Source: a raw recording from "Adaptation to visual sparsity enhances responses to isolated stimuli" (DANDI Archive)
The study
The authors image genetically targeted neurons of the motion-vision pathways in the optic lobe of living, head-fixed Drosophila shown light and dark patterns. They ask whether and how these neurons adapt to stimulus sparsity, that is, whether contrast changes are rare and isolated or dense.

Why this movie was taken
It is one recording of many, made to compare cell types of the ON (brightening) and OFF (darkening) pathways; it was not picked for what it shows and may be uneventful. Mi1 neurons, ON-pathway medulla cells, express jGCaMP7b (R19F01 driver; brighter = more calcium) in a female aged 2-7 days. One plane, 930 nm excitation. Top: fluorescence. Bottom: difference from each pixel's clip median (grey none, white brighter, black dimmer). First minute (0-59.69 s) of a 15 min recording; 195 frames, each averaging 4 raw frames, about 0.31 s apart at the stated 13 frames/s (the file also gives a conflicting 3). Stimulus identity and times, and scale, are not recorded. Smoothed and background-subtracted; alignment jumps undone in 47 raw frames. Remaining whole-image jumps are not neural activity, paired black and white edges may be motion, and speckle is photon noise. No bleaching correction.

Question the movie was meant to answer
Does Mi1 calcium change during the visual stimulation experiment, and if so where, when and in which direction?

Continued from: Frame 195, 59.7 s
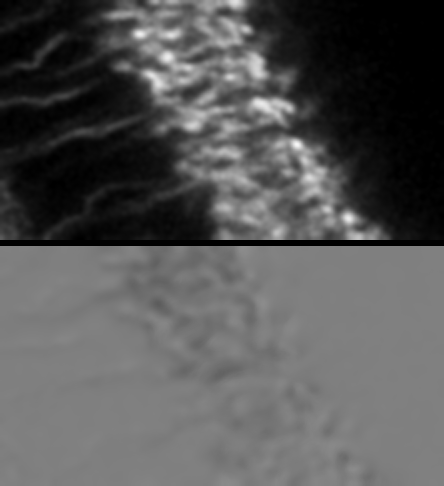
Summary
Mi1 neurons carry brightening signals through the medulla, about one cell per column. Other work shows that light lifts a glutamatergic and GABAergic inhibition, in which GluClα and Rdl take part (PMC6845231), so calcium enters the arbors that drive T4. Here, neurites ran into one dense arbor layer, probably M9-10.

Calcium very probably changed with the stimulus in three ways. After a strong rise in the first 1.5 s, which may partly be the recording starting up, the whole layer swung up and down about every 2.0 s, seven times from 4.3 to 17.2 s, by roughly 10% either side of its median. The swings then stopped. Slower, patchier changes followed: one strip of columns low at 23.1-25.2 s, several groups low at 32.6-36.6 s, and a shared fall to 12% below at 45.8 s. Finally, brief waves crossed the columns, clearly from the far end to the uppermost columns at 47.1-47.7 s and the opposite way at 55.7-56.3 s, and more weakly near 28 and 38.8 s.

The arbor layer was also displaced as a whole at 4.3-7.1 s and 54.5-55.1 s. The light near rim and dark far rim in those frames came from displacement, but the 2 s rhythm continued through the first of them.

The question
Yes: Mi1 calcium changes in both directions. Full-layer swings occur at 4.3-17.2 s, in step in all columns but about three times larger in those farthest along than in the uppermost. Later changes are local or travel from column to column.

The stimulus is not recorded, so flashes and moving edges are inferences. They are supported by a second Mi1 fly, filmed from the start of its own recording, which shows the same 2 s rhythm, ending at the same time, and similar slow changes afterwards. Bleaching, laser fluctuation and movement cannot account for that, nor for waves that cross columns. One minute cannot test adaptation to sparsity.

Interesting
1. Calcium swung every 2.0 s in all columns at once, with high phases slightly longer than low ones and peaks shrinking from about 15% to 7%. Full-field light alternating with darkness is the likely cause. Confidence is high that this is visual, low on whether the decline is adaptation or bleaching. Logged stimulus times and a calcium-insensitive red marker would tell.

2. Waves crossed the layer in about 0.6 s, in opposite directions at 47.1-47.7 and 55.7-56.3 s. Bright edges moving in opposite directions would release Mi1 columns in turn. Confidence is fairly high in the two strong waves, low in the two weak ones, and each spans only three frames. Faster imaging with known edge directions would resolve them.

3. One strip of columns dimmed at 23.1-25.2 s while the uppermost columns did not. Local darkening or light in the inhibitory surround could do this. Confidence is moderate that calcium fell, low on why; mapping receptive fields with small spots would test it.

4. Both displacements began with blurring, then carried the layer toward the neurites. They last about as long as the 47 raw frames (3.6 s) whose alignment jumps were undone, so alignment is at least as likely as a muscle tug. Checking the unaligned frames and filming the proboscis and legs would decide.

